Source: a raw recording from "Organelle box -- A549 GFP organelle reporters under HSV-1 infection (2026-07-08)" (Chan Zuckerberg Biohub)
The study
Live A549 human lung adenocarcinoma cells, each well carrying one GFP-tagged organelle marker, are left uninfected or infected with mCherry-tagged herpes simplex virus 1 (HSV-1) at MOI 3 and imaged on a spinning-disk confocal every 3 h. The collection pairs organelle, label-free, nuclear and virus signals in the same fields.

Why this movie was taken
It is one uninfected control field (well A2) of 18 control and 32 infected fields filmed with this marker; it was not chosen for what it shows. Top left: GFP-TOMM20, mitochondrial outer membrane, a maximum projection that may not span the whole cell depth. Top right: label-free phase, one plane. Bottom left: the virus's mCherry channel, one plane; no virus was added to this well. Bottom right: Hoechst (DNA), one plane. There are 7 frames, at 0, 3, 6, 9, 12, 15 and 18 h after virus was added to the infected wells; 0.351 µm per pixel. Contrast is fixed, with gamma 0.7 for fluorescence, and the brightest parts can saturate. Bleaching, drift and focus are uncorrected. Cells can move, divide or detach unseen between frames.

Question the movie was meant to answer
Without infection, what do the mitochondrial marker, cell shape, cell number and nuclei do over 18 h, as a baseline for the infected wells?

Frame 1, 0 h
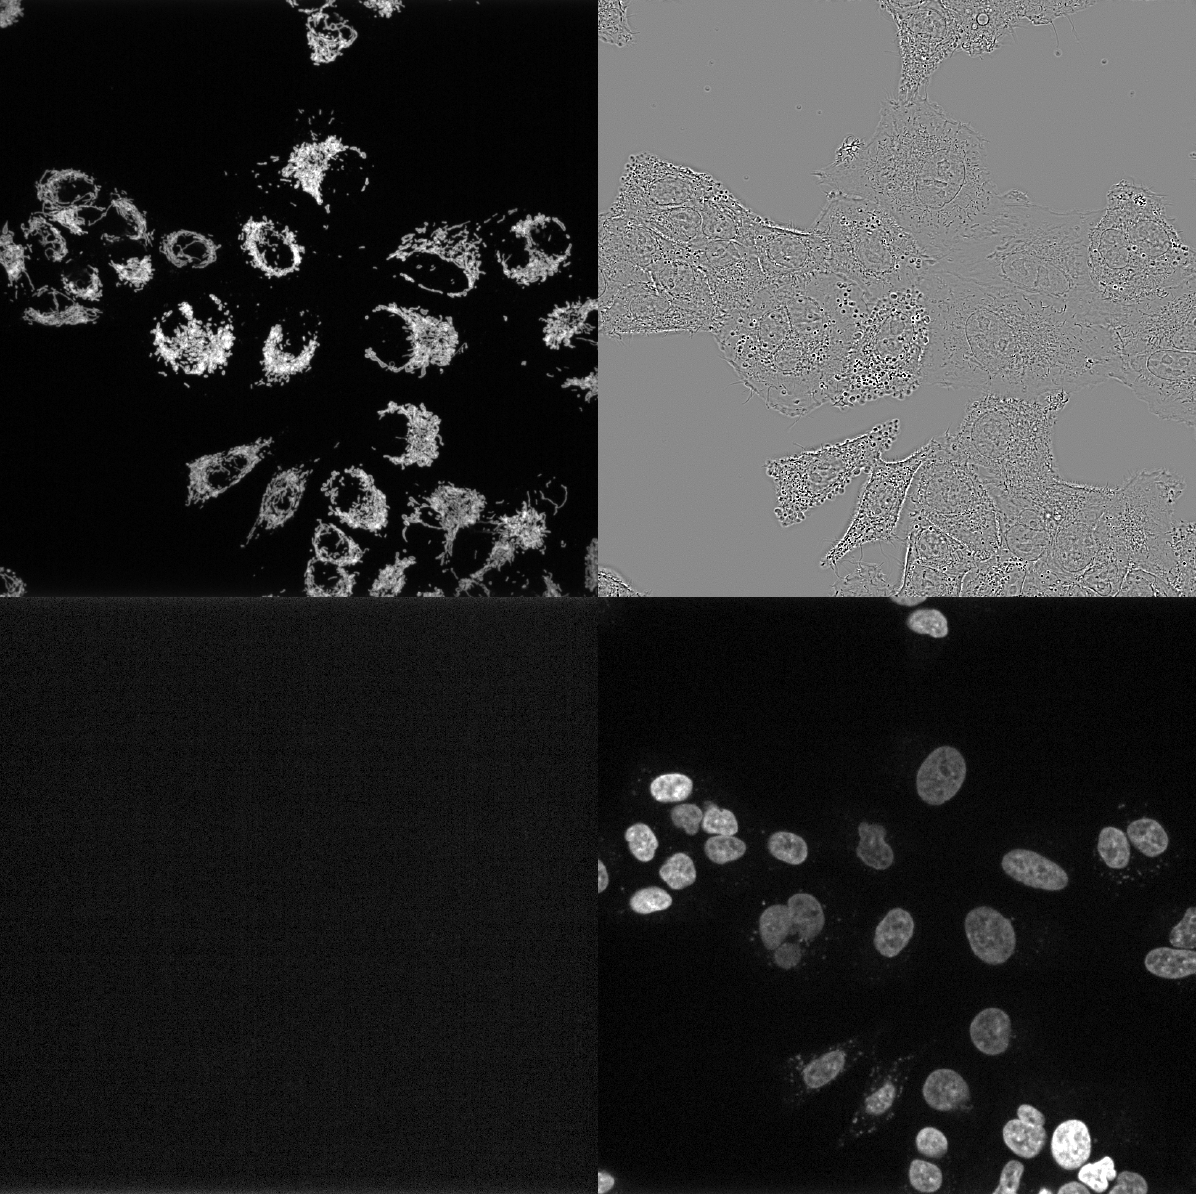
A549 cells are flat, migratory epithelial tumour cells. Their mitochondria normally fuse, divide and travel along microtubules, which tend to gather them around the nucleus. TOMM20 is an import receptor in the outer membrane, so the GFP tag reports where mitochondria are and what shape they take, not their membrane potential or ATP output. HSV-1 is known from other work to remodel nuclei, round cells up and redistribute mitochondria; this well shows what growth, movement and repeated imaging do without virus.

At the start the cells are attached and spread in a loose sheet with open substrate around it. Their mitochondria occupy only the central cytoplasm, as rings or one-sided crescents hugging the nucleus, while the thin lamellae seen in phase hold only scattered pieces. The crescents probably mark the microtubule-organizing side. Network form already varies: fine threads in the small crowded cells, thicker, shorter rods in several large spread ones. Some cells are packed with phase-visible droplets or vacuoles of unknown content.

The nuclei look interphase, with no clear mitotic figure, but differ in size and Hoechst brightness; one cell has a cluster of nuclei or lobes, probably from an earlier faulty division. Cytoplasmic Hoechst specks in two spindly cells could be mitochondrial DNA or dye in lysosomes. The mCherry channel shows only background.

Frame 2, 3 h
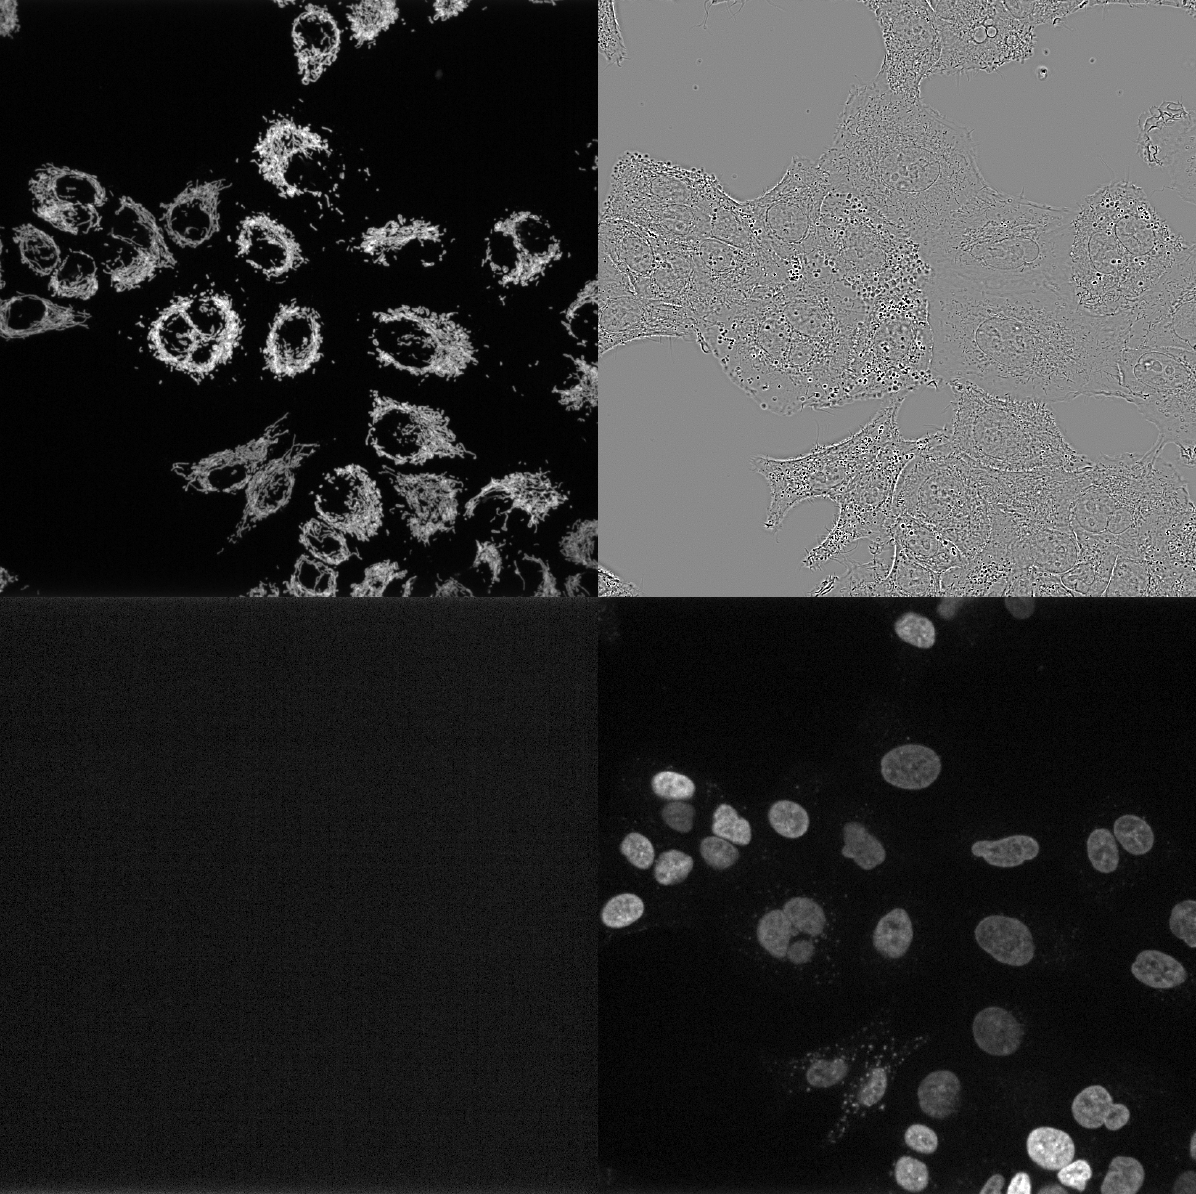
The uninfected cells are moving and reshaping, and their mitochondria are rearranging with them. Several one-sided crescents have opened into fuller rings, and in the multinucleate cell mitochondria now run between the nuclei as well as around them. One-sidedness is therefore not a fixed feature of these cells, which weakens my reading of it as a marker of the microtubule-organizing side. Part of the change may be sampling depth, since more mitochondria now show over the nuclei.

Networks seem to follow cell shape. The two spindly cells have spread and met their neighbours, and their mitochondria stretch into the extensions as long threads, probably along microtubules. One large cell shows the reverse: its mitochondria have gathered into a band beside a nucleus that has become narrower and indented, perhaps through mechanical squeezing.

The traceable nuclei persist without a mitotic figure. Hoechst specks in the spindly cells are more conspicuous, their identity still open. mCherry stays at background, so this remodelling needs no virus.

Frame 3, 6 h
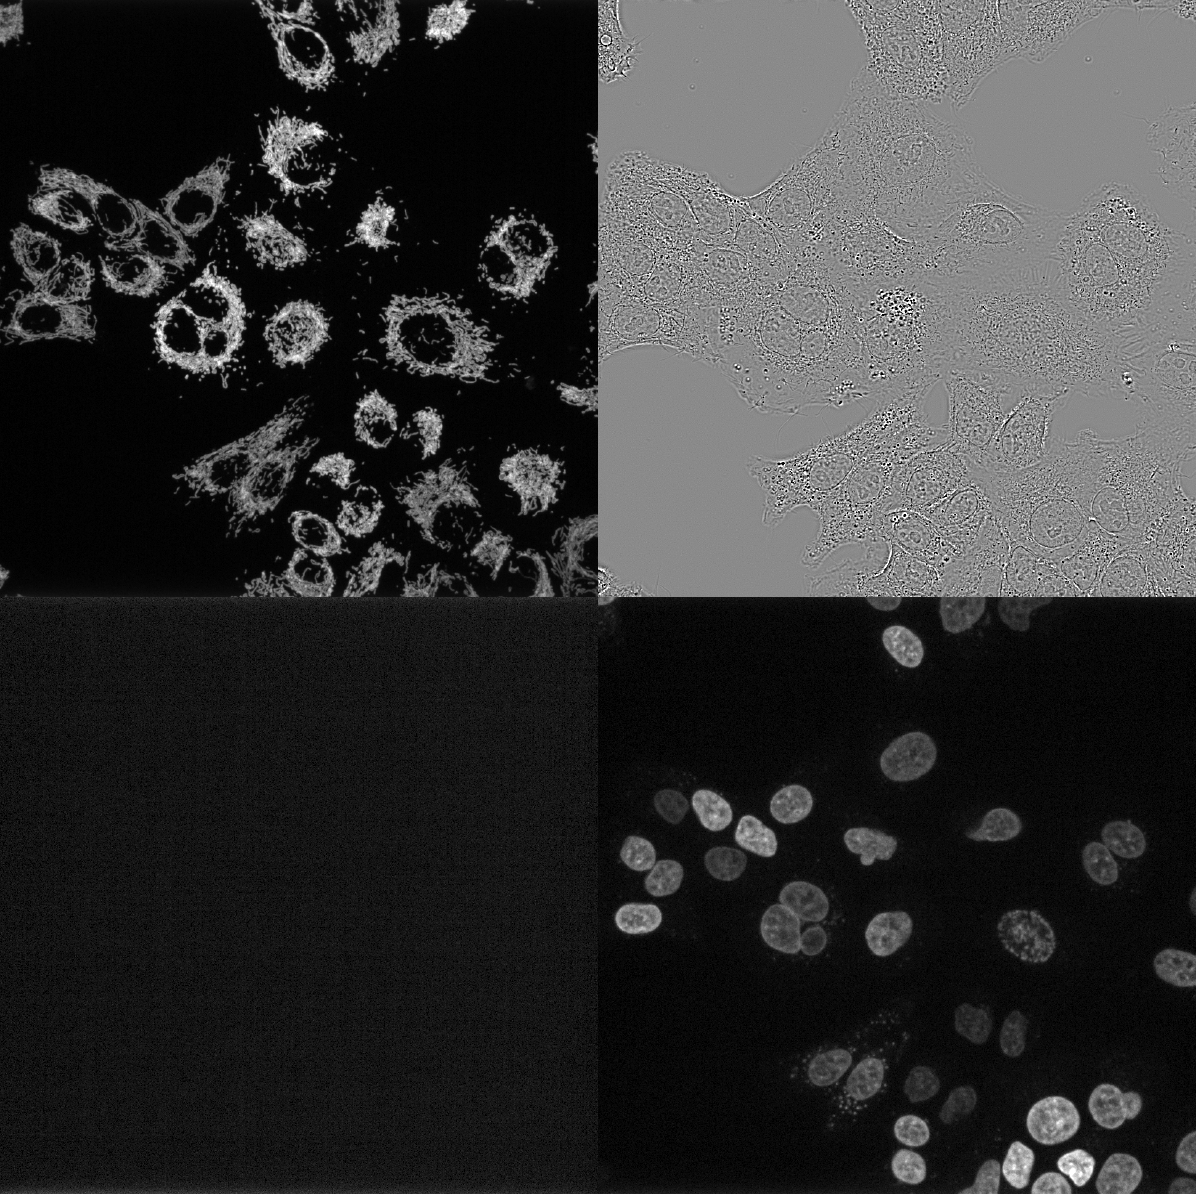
The uninfected cells are proliferating. Two large cells that each had one broad, round nucleus at 3 h have been replaced by pairs of smaller, dimmer nuclei, with phase boundaries now between the partners. Each almost certainly divided unseen, rounding, splitting and respreading within 3 h. Mitochondria went to all four daughters, where they form compact caps or partial rings, probably because the cells have only recently respread. Mitosis normally involves Drp1-driven mitochondrial fission, but that phase was missed.

A third large cell may be next: its chromatin has become coarsely speckled, as in early prophase, although a different focal slice could exaggerate this. Its mitochondria are still threads, so any condensation has come before network breakup.

The cell with the indented nucleus now has a tailed nucleus and mitochondria clumped beside it, which fits continued deformation. In a neighbouring cell, droplets have gathered near the nucleus and mitochondria cover it. Compact mitochondria and altered nuclei therefore occur without virus; mCherry remains at background.

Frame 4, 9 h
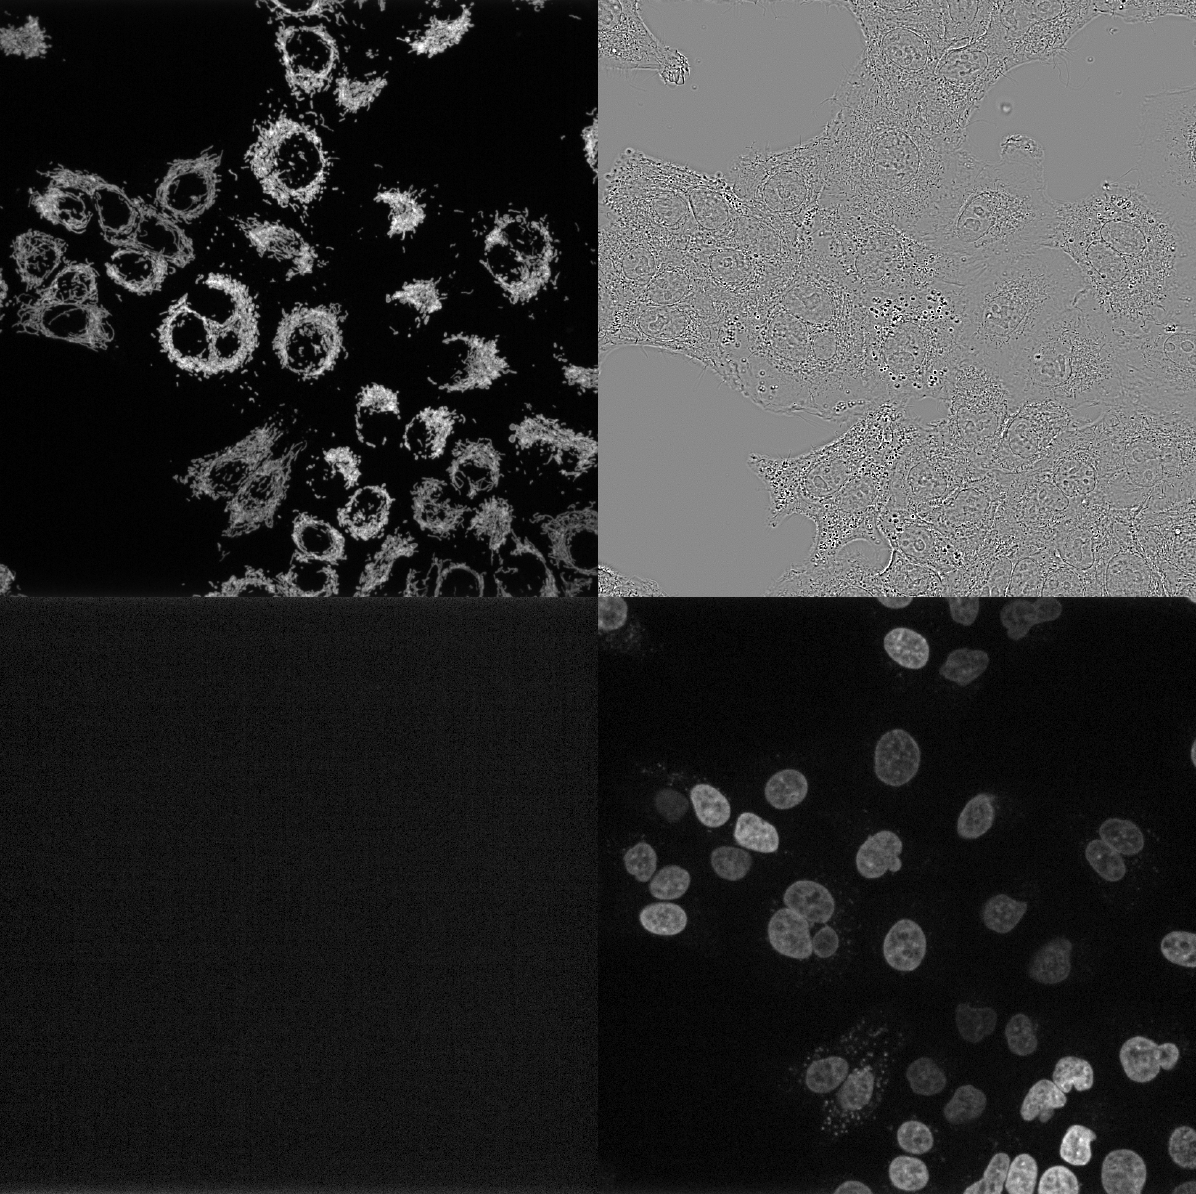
The cells keep dividing. The cell with speckled chromatin at 6 h has become two cells with smaller, dimmer nuclei, which supports the early-prophase reading. Its long mitochondrial threads have been shared into two compact tufts, one beside each nucleus. Nearby, a cell with one large, bright nucleus has probably also divided: two indented nuclei lie there now, but these daughters have curled threads, so compaction is not obligatory after division. Fragmentation during mitosis, if it occurred, went unseen. Among the earlier daughters, one partial network is now nearly a ring, while another has gone the other way, from a near-ring to a cap with a thin strand. Redistribution after division is therefore uneven and can run in either direction.

The tailed nucleus is a smooth oval again, with mitochondria in a crescent, so its distortion was reversible, although its section in this plane is still smaller than at the start. In the droplet-filled cell, droplets have dispersed and mitochondria form a ring. mCherry remains at background, so these shifts are baseline behaviour.

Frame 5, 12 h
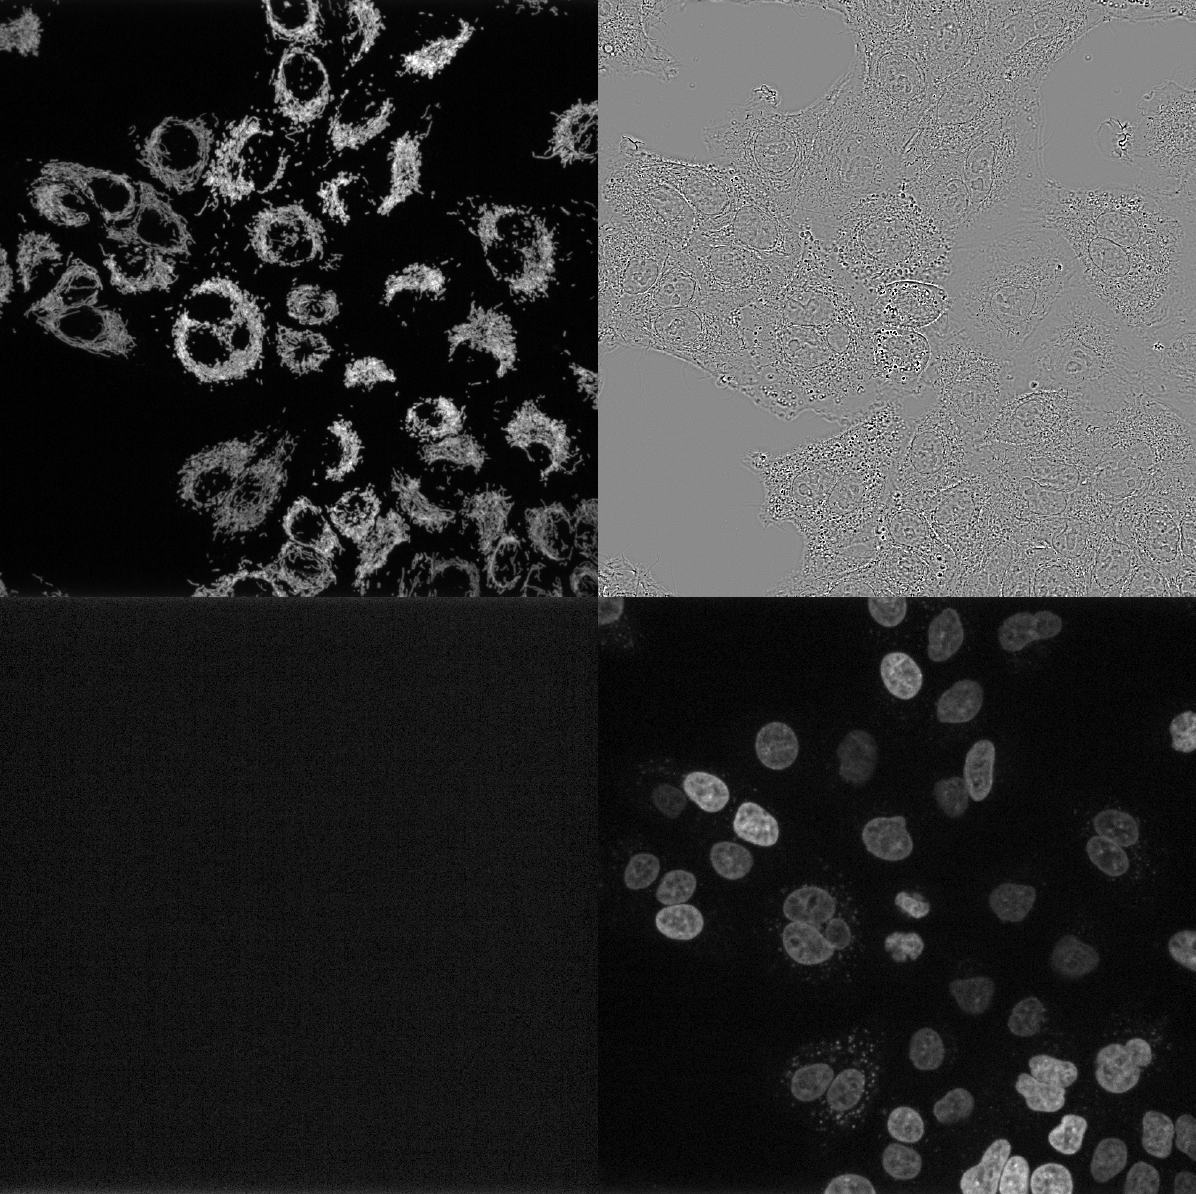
A division has now been caught in progress. The droplet-filled cell, which had one large nucleus at 9 h, is now two small rounded daughters with sharp phase borders. Their compact, uneven-edged chromatin fits telophase or very early G1. Both inherited droplets and similar mitochondrial shares, so this cargo did not prevent division.

Their mitochondria form rosettes of short, partly radial threads around and over the chromatin. They are not reduced to dots, but the mother already had short rods, so mitotic Drp1 fission cannot be judged. Because these daughters have mitochondria on most sides, the one-sided caps in earlier daughters probably form during respreading.

Elsewhere, an extra nucleus with its own small mitochondrial crescent suggests another unseen division, though its mother is uncertain. A lobed nucleus has become rounder as its mitochondria changed from a band to a ring, while a large neighbouring ring has opened. With mCherry at background, rounding, small dense nuclei and mitochondrial redistribution all belong to the uninfected baseline.

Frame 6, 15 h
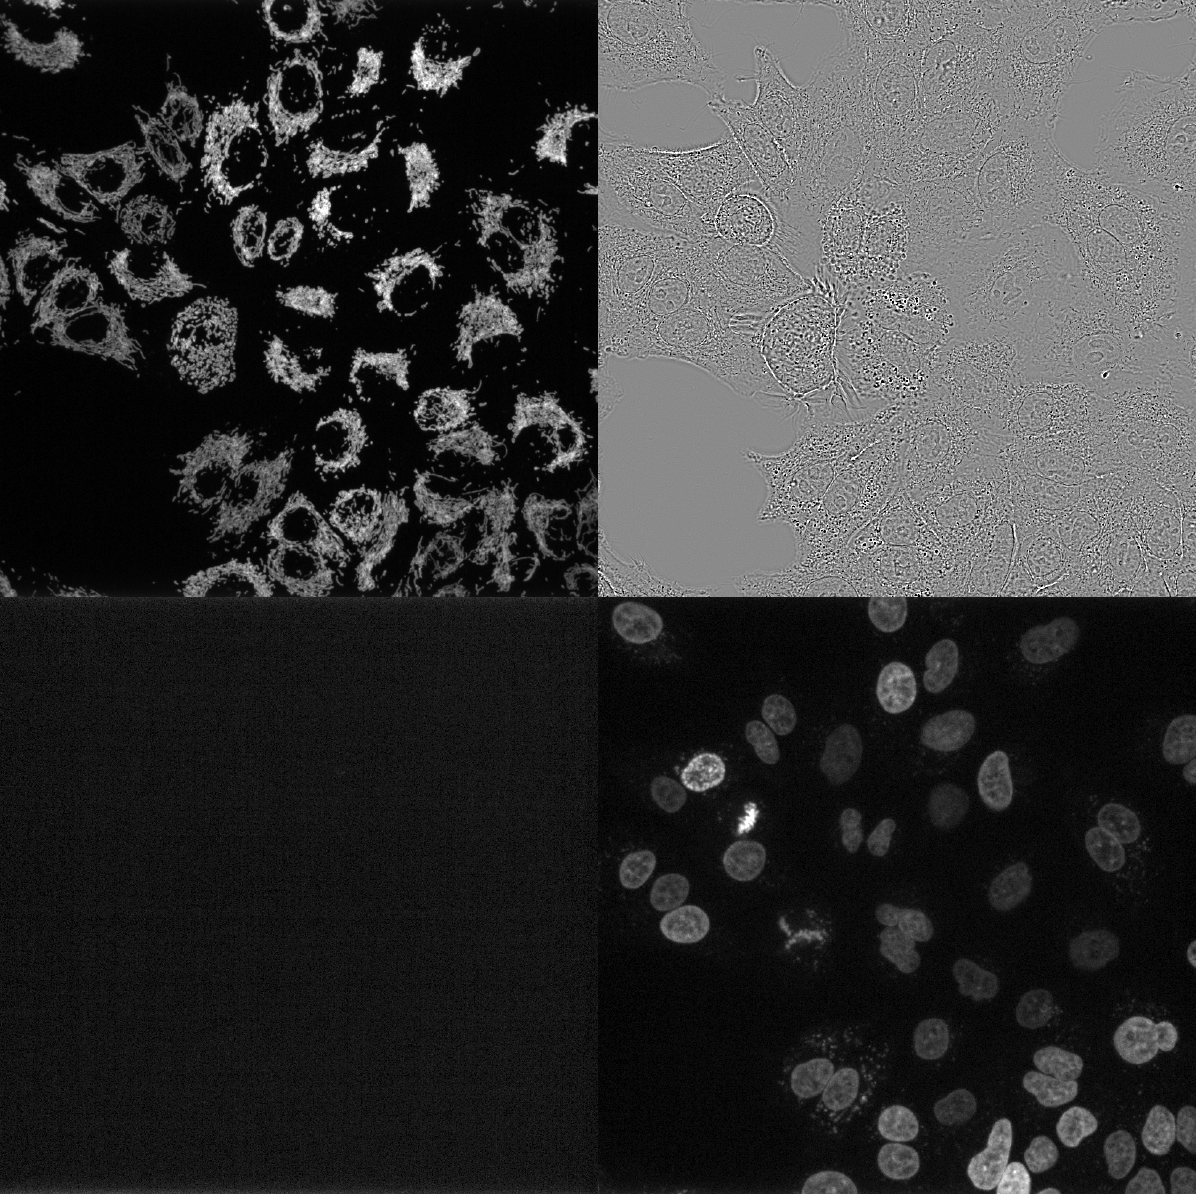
The uninfected cells are now in mitosis at several stages, and their mitochondria respond differently. One cell has rounded up around a dense metaphase-like plate. Its mitochondria have left the close wrapping around the nucleus and lie loosely through the rounded cytoplasm, but many are still curved threads several µm long, with only some short pieces. A neighbour with coarsely condensed chromatin, probably prophase, still has a full thread network. Thorough breakup is therefore not needed to reach metaphase here. In other cells, mitotic Cdk1 phosphorylates Drp1 at Ser616 to drive fission, and mitochondria are usually described as fully fragmented by metaphase (PMC8595210); this cell shows at most a mild version.

The multinucleate cell has entered mitosis too. It has rounded, leaving retraction fibres, and its mitochondria are mostly separate short rods and dots. They were already short where they could be resolved in the dense ring at 12 h, so part of the change may be spreading apart rather than new fission. Its nuclei have given way to one irregular, branched chromosome array, perhaps prometaphase or a multipolar spindle; a single plane cannot decide.

Two more pairs of small nuclei replace single ones, their mitochondria already threadlike rings. The telophase daughters of 12 h have respread with lobed nuclei, and their rosettes have become a cap and a crescent, supporting my respreading idea. mCherry stays at background.

